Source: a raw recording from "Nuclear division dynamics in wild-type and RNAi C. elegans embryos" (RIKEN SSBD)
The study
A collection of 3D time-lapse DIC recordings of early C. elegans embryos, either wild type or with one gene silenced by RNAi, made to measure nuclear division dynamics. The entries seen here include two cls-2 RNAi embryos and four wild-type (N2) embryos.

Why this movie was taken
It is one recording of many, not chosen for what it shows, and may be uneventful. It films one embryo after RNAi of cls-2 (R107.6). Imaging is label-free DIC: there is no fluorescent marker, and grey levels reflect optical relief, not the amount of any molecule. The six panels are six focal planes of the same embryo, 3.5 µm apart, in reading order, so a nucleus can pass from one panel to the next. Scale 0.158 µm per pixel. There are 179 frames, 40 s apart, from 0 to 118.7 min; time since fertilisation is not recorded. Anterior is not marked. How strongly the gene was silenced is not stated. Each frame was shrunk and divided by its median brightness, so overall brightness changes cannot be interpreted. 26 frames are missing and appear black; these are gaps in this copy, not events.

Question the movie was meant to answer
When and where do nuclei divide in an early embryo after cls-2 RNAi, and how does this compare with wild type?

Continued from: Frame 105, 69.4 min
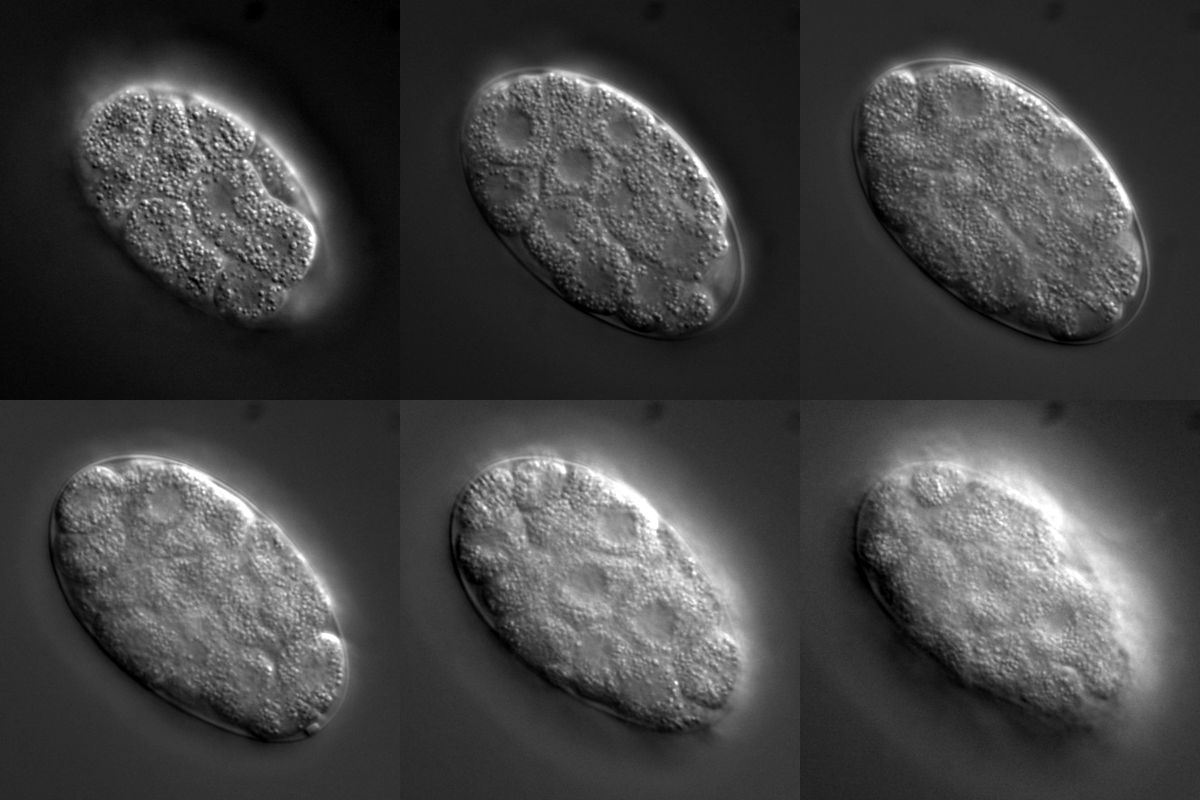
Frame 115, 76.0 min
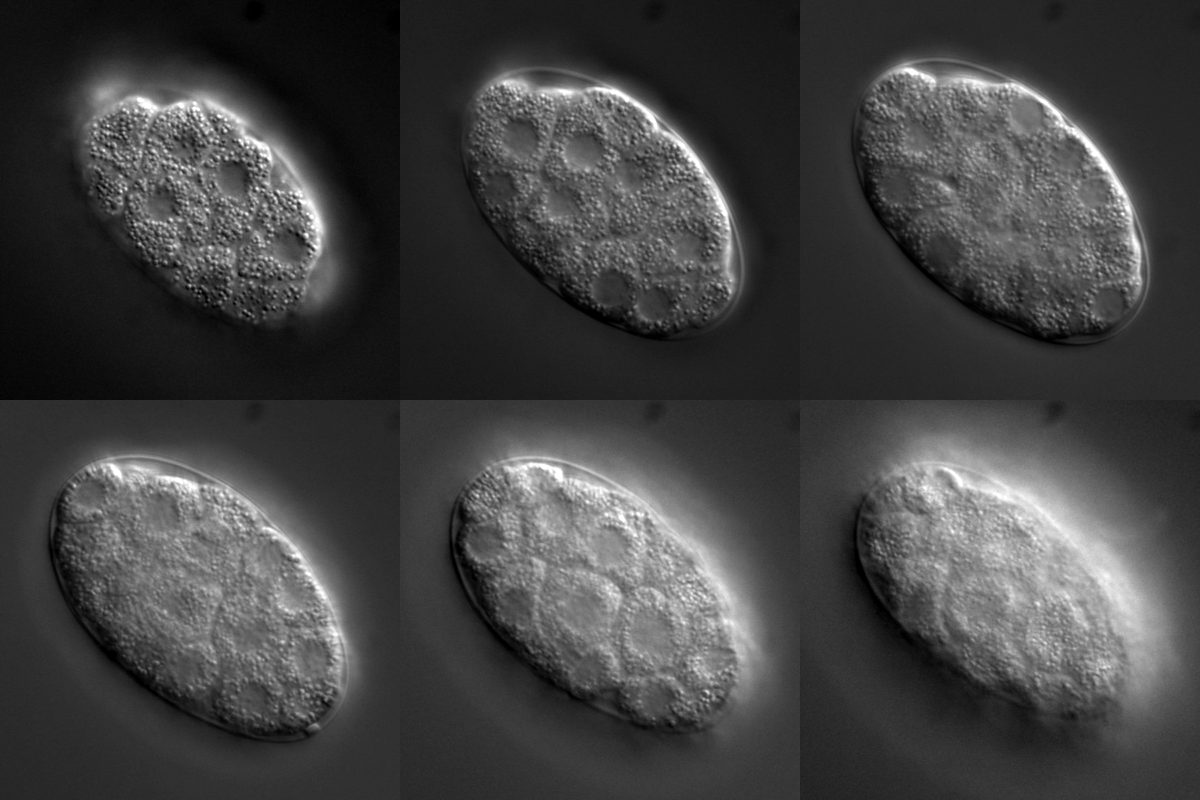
The AB lineage is completing its fourth division, so the embryo probably has about 24 cells, although I cannot count every nucleus. The lobed cell near the anterior end separates into rounded cells by 70.7 min, answering whether its furrow would close. Nuclei reappear there from 72.7 min and become crisp by 76.0 min as the clefts flatten. Two round nuclei also emerge side by side one plane deeper, probably sisters. No obvious binucleate cell or micronucleus appears, though small errors remain undetectable.

The probable C daughters stay in interphase. Two deep central cells, probably MSa and MSp, develop broad clearings ringed by granules and sharply outlined cell borders by 76.0 min. They are probably approaching mitosis, but breakdown of their nuclear envelopes is not clear.

Between 74.0 and 76.0 min, posterior cells pull away from the eggshell and flatten across several planes. Contractility could cause this, perhaps before gastrulation, but no cell is clearly moving inward; repacking after AB division is equally plausible.

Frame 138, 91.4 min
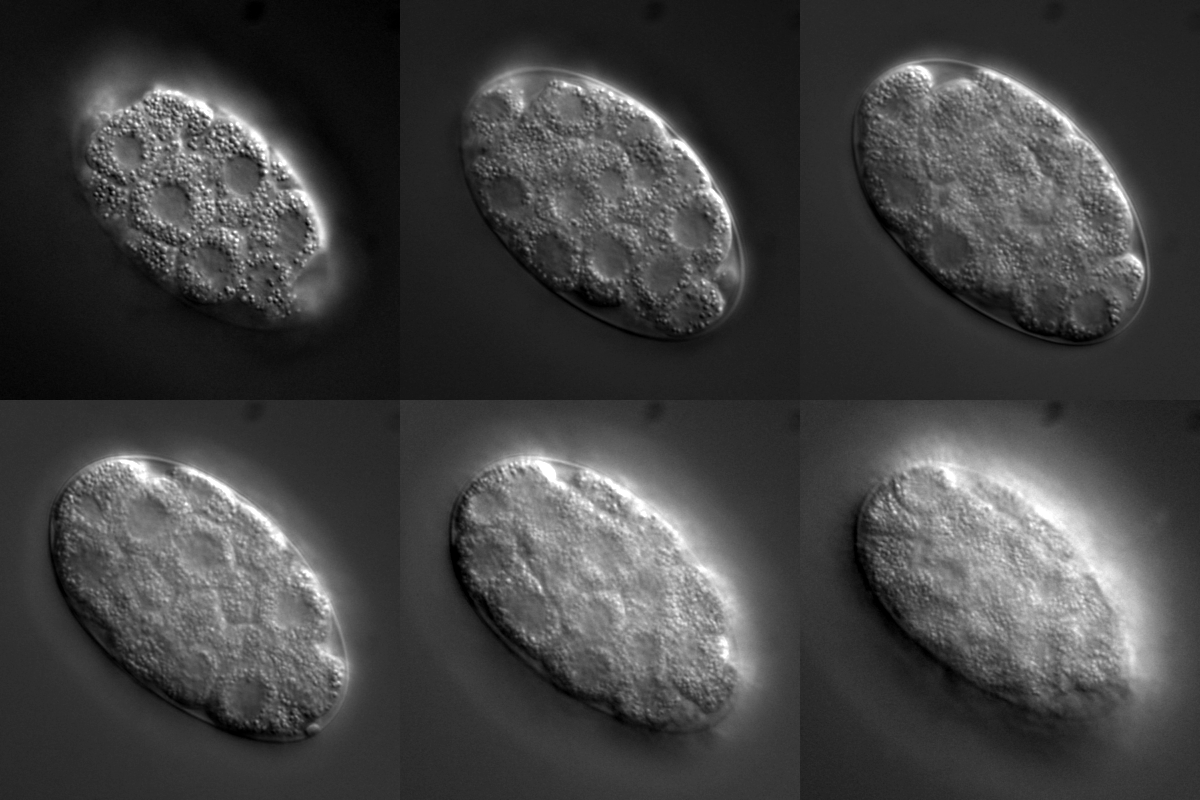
The slower-cycling lineages divide again while AB cells stay in interphase, so lineage-specific clocks now set the order of division. The two large deep cells, probably MSa and MSp, lose their broad clearings between 77.4 and 78.7 min, about 21 min after MS did. Smaller, closely packed nuclei occupy that region by about 84 min, so both have probably divided. This interval is close to the 22–24 min known for wild-type MSa and MSp [PMC4152275].

The two C daughters follow in the posterior upper planes. Their large nuclei stay crisp to 84.7 min, are lost between 86.0 and 87.4 min, about 25 min after C's own nucleus, and give way to smaller round nuclei from 88.0 min. A neighbouring cell surface at the posterior rounds up and then flattens over the same minutes, probably through mitotic cortical tension. The uppermost AB nuclei remain round and enlarge, so AB's fifth round has not clearly begun.

A gap between the posterior ventral cells and the eggshell widens to about 84 min, then narrows. This coincides with the 26–28-cell stage, when Ea and Ep ingress in wild type [PMC4152275]. Two large round nuclei, possibly Ea and Ep, lie deep there, but I cannot see cells closing over them. Gross division failure is still not evident.

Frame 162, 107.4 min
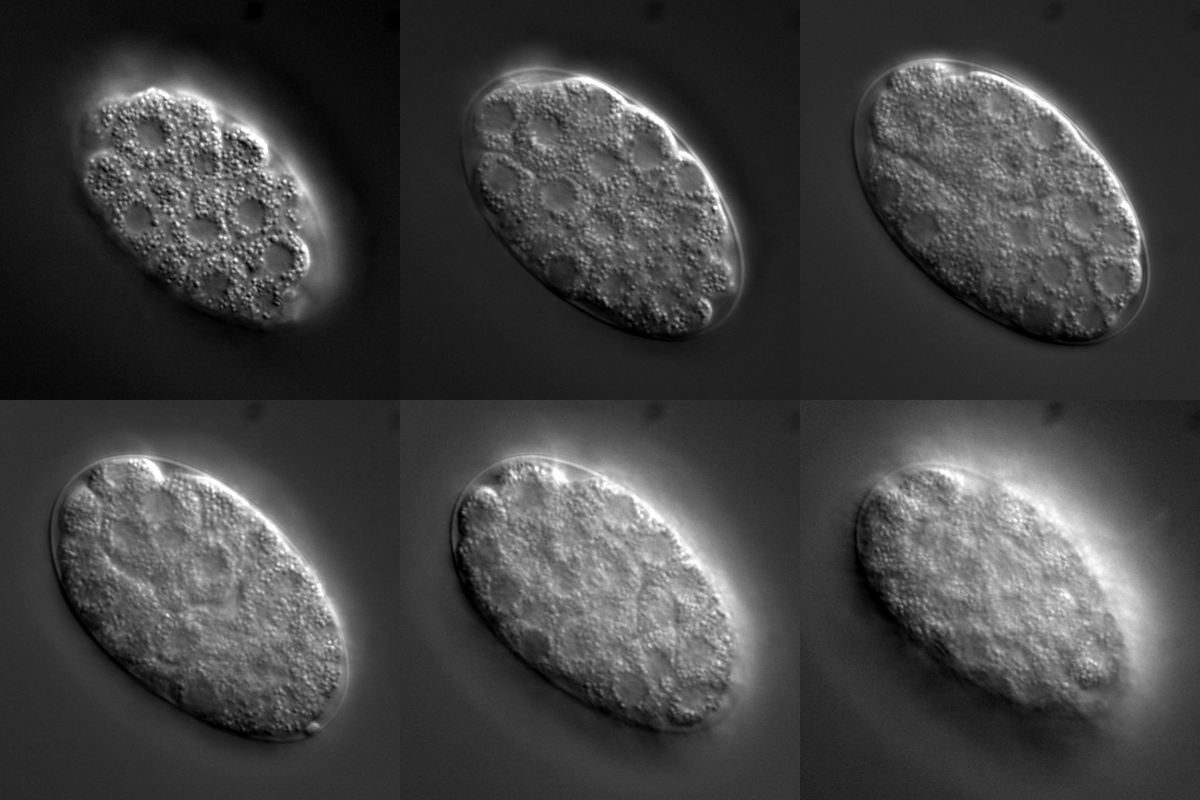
The embryo goes through its fifth AB division, which packs more and smaller cells into the same eggshell volume. Upper AB nuclei stay round to about 93 min and most are lost by 96 min, some 26 min after the previous AB wave, so the cycle has lengthened again. At 91.4 min the top plane held about five large nuclei; by 107.4 min it holds roughly seven clearly smaller ones. Uppermost cells round up behind deep clefts at 94.0–96.7 min, most strongly toward the polar-body end, probably as mitotic cortical tension rises, and most of these clefts are shallower by 99.4 min. Entry is staggered: one large upper nucleus is still intact at 96.7 min among smaller-nucleated neighbours, its place is granular at 99.4 min, and two small nuclei, probably sisters, lie nearby at 104.7 min.

Two large deep posterior nuclei, probably Ea and Ep, also disappear between about 93 and 96 min, some 37 min after E's. The long E cycle of wild type, 40–42 min against 22–24 min for MS daughters [PMC4152275], is therefore broadly kept.

A lobe at the anterior end flattens and reappears, and later contains a round nucleus, so it is a changing bulge and not clearly a newly cleaved cell. A long border separating posterior cells sharpens at mid-depth by 107.4 min. Gastrulation is plausible at this stage, but no ingression can be followed. Single round nuclei return after cleavage, so repeated divisions still show no gross failure.

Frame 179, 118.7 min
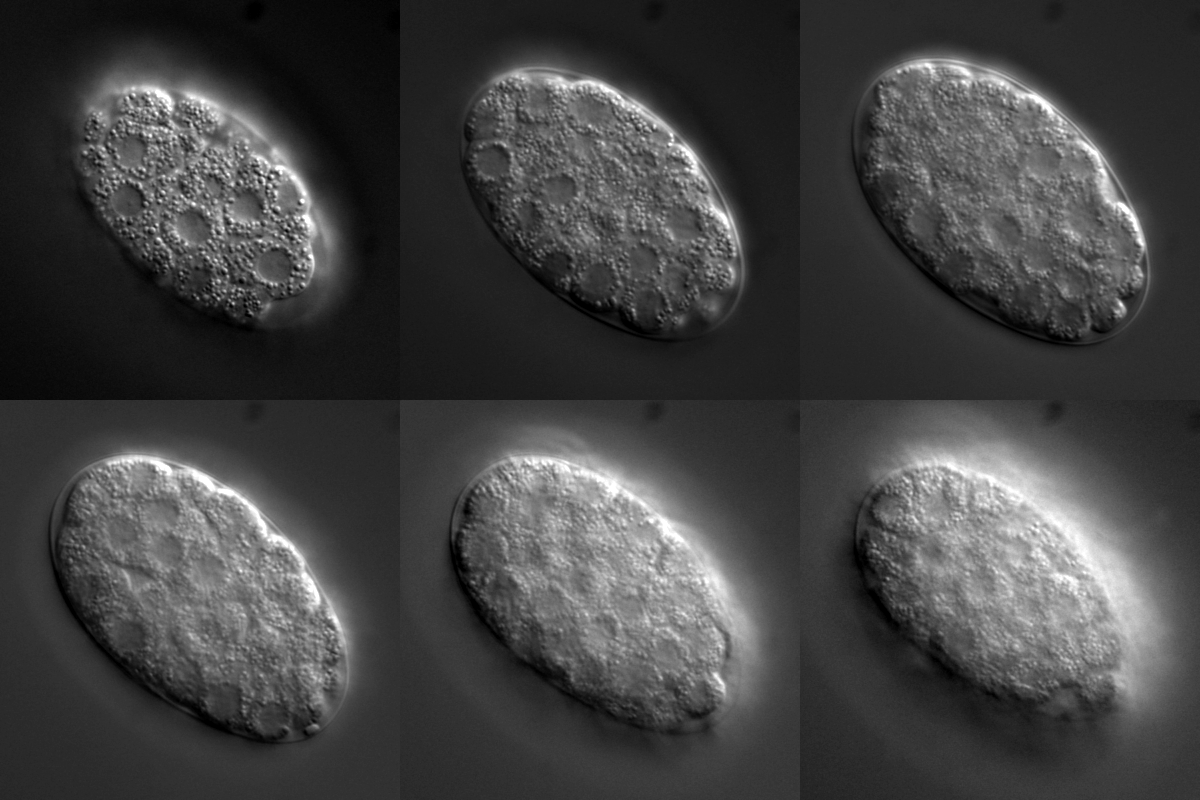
Another staggered group of divisions begins, led by cells toward the posterior pole and along one flank. Posterior nuclei in the upper two planes are lost first, between 113.4 and 114.7 min; flank nuclei nearer the middle follow at 116–117.4 min as their cells become granular. These uppermost cells round up behind deep clefts from 113.4 min, most strongly at 114.7–116.7 min, then flatten by 118.7 min. I cannot trace sister pairs. The earliest cells divide about 27 min after the C daughters did and lie where C descendants are expected, so they may be C granddaughters; later ones may begin AB's sixth round, about 22 min after the fifth.

Nearer the polar-body end, several upper nuclei stay round throughout, including the most anterior one, so these cells remain in interphase. Small lobes persist beside a gap at that anterior end; contractility or repacking could explain both, and ingression still cannot be followed.

Across the movie, division order and lengthening AB cycles broadly resemble known wild-type development, and every cleavage I could follow was completed. The extra nucleus-like spheres seen early, in AB, P1 and possibly ABa, suggest mild chromosome missegregation. Partial silencing or help from other CLASPs could explain why cytokinesis survived, but DIC cannot confirm either.

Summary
The embryo couples nuclear cycles to oriented, unequal cleavage. Microtubules join and place the pronuclei and build spindles, while cortical actomyosin furrows the cells. The zygote passed from pseudocleavage (0.0 min) to pronuclear meeting (1.3 min) and divided unequally at about 8–10 min. AB cleaved at about 22 min and P1 at 24.7 min, giving a normal-looking four-cell diamond with P2 opposite the polar body. AB daughters divided at 36–38 min, EMS at about 40 min and P2 at about 43 min, making eight cells. Slower lineages then divided between AB rounds: MS and E lost their nuclei at 57–58 min, C at about 60 min, MSa and MSp at 77–79 min, and the C daughters at 86–87 min. Nuclei became smaller and more numerous within a constant eggshell. The embryo partly rolled after 42.7 min, so names of later AB cells are tentative. The main abnormality is a second, smaller nucleus-like sphere beside the main nucleus in both AB and P1.

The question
The movie answers this partly. Division timing and place are clear up to eight cells: AB's nucleus was lost near 19 min and P1's after 21.3 min, a lag of roughly 2–2.7 min that two wild-type embryos of the set also show. AB envelope breakdown recurred near 19, 34, 50, 67 and 93–96 min, so intervals lengthened from about 15 to 26 min; a sixth round may begin near 116 min. MSa and MSp took about 21 min and the probable E daughters about 37 min, broadly like the wild-type 22–24 and 40–42 min [PMC4152275]. Order, geometry and cytokinesis thus resemble wild type. The extra spheres do not: three wild-type embryos and the second cls-2 RNAi embryo showed no persistent one at two cells. Knockdown strength is unknown and the spheres' DNA content was not imaged, so one embryo cannot show how much CLS-2 matters.

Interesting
1. AB and P1 each held an extra sphere, about 4–5 µm and 3 µm across, from 14.7 min until around the time their main nuclei broke down. Similar lobes appeared in ABa (29–32 min) and one AB descendant (57–63 min). The two-cell spheres are clear and probably micronuclei from missegregated chromosomes; confidence is moderate for AB and P1 and low for the later lobes, since centrosome regions could look similar. Histone, lamin and γ-tubulin markers would distinguish these, and CLS-2 staining would measure depletion.

2. The embryo partly rolled from 42.7 to about 48 min: nuclei rose on one flank and sank on the other. Chiral cortical flow or turning under compression could cause this. I am fairly confident of the motion, not its cause. Test it by tracking histone and myosin reporters in uncompressed and compressed embryos, with and without cls-2 RNAi.

3. A gap opened between the posterior ventral cells and the eggshell from about 75 to 84 min, near the stage when Ea and Ep ingress in wild type. It could mark the start of gastrulation or only repacking. The gap is clear; ingression is not. Membrane and endoderm markers would show whether Ea and Ep are covered by their neighbours.

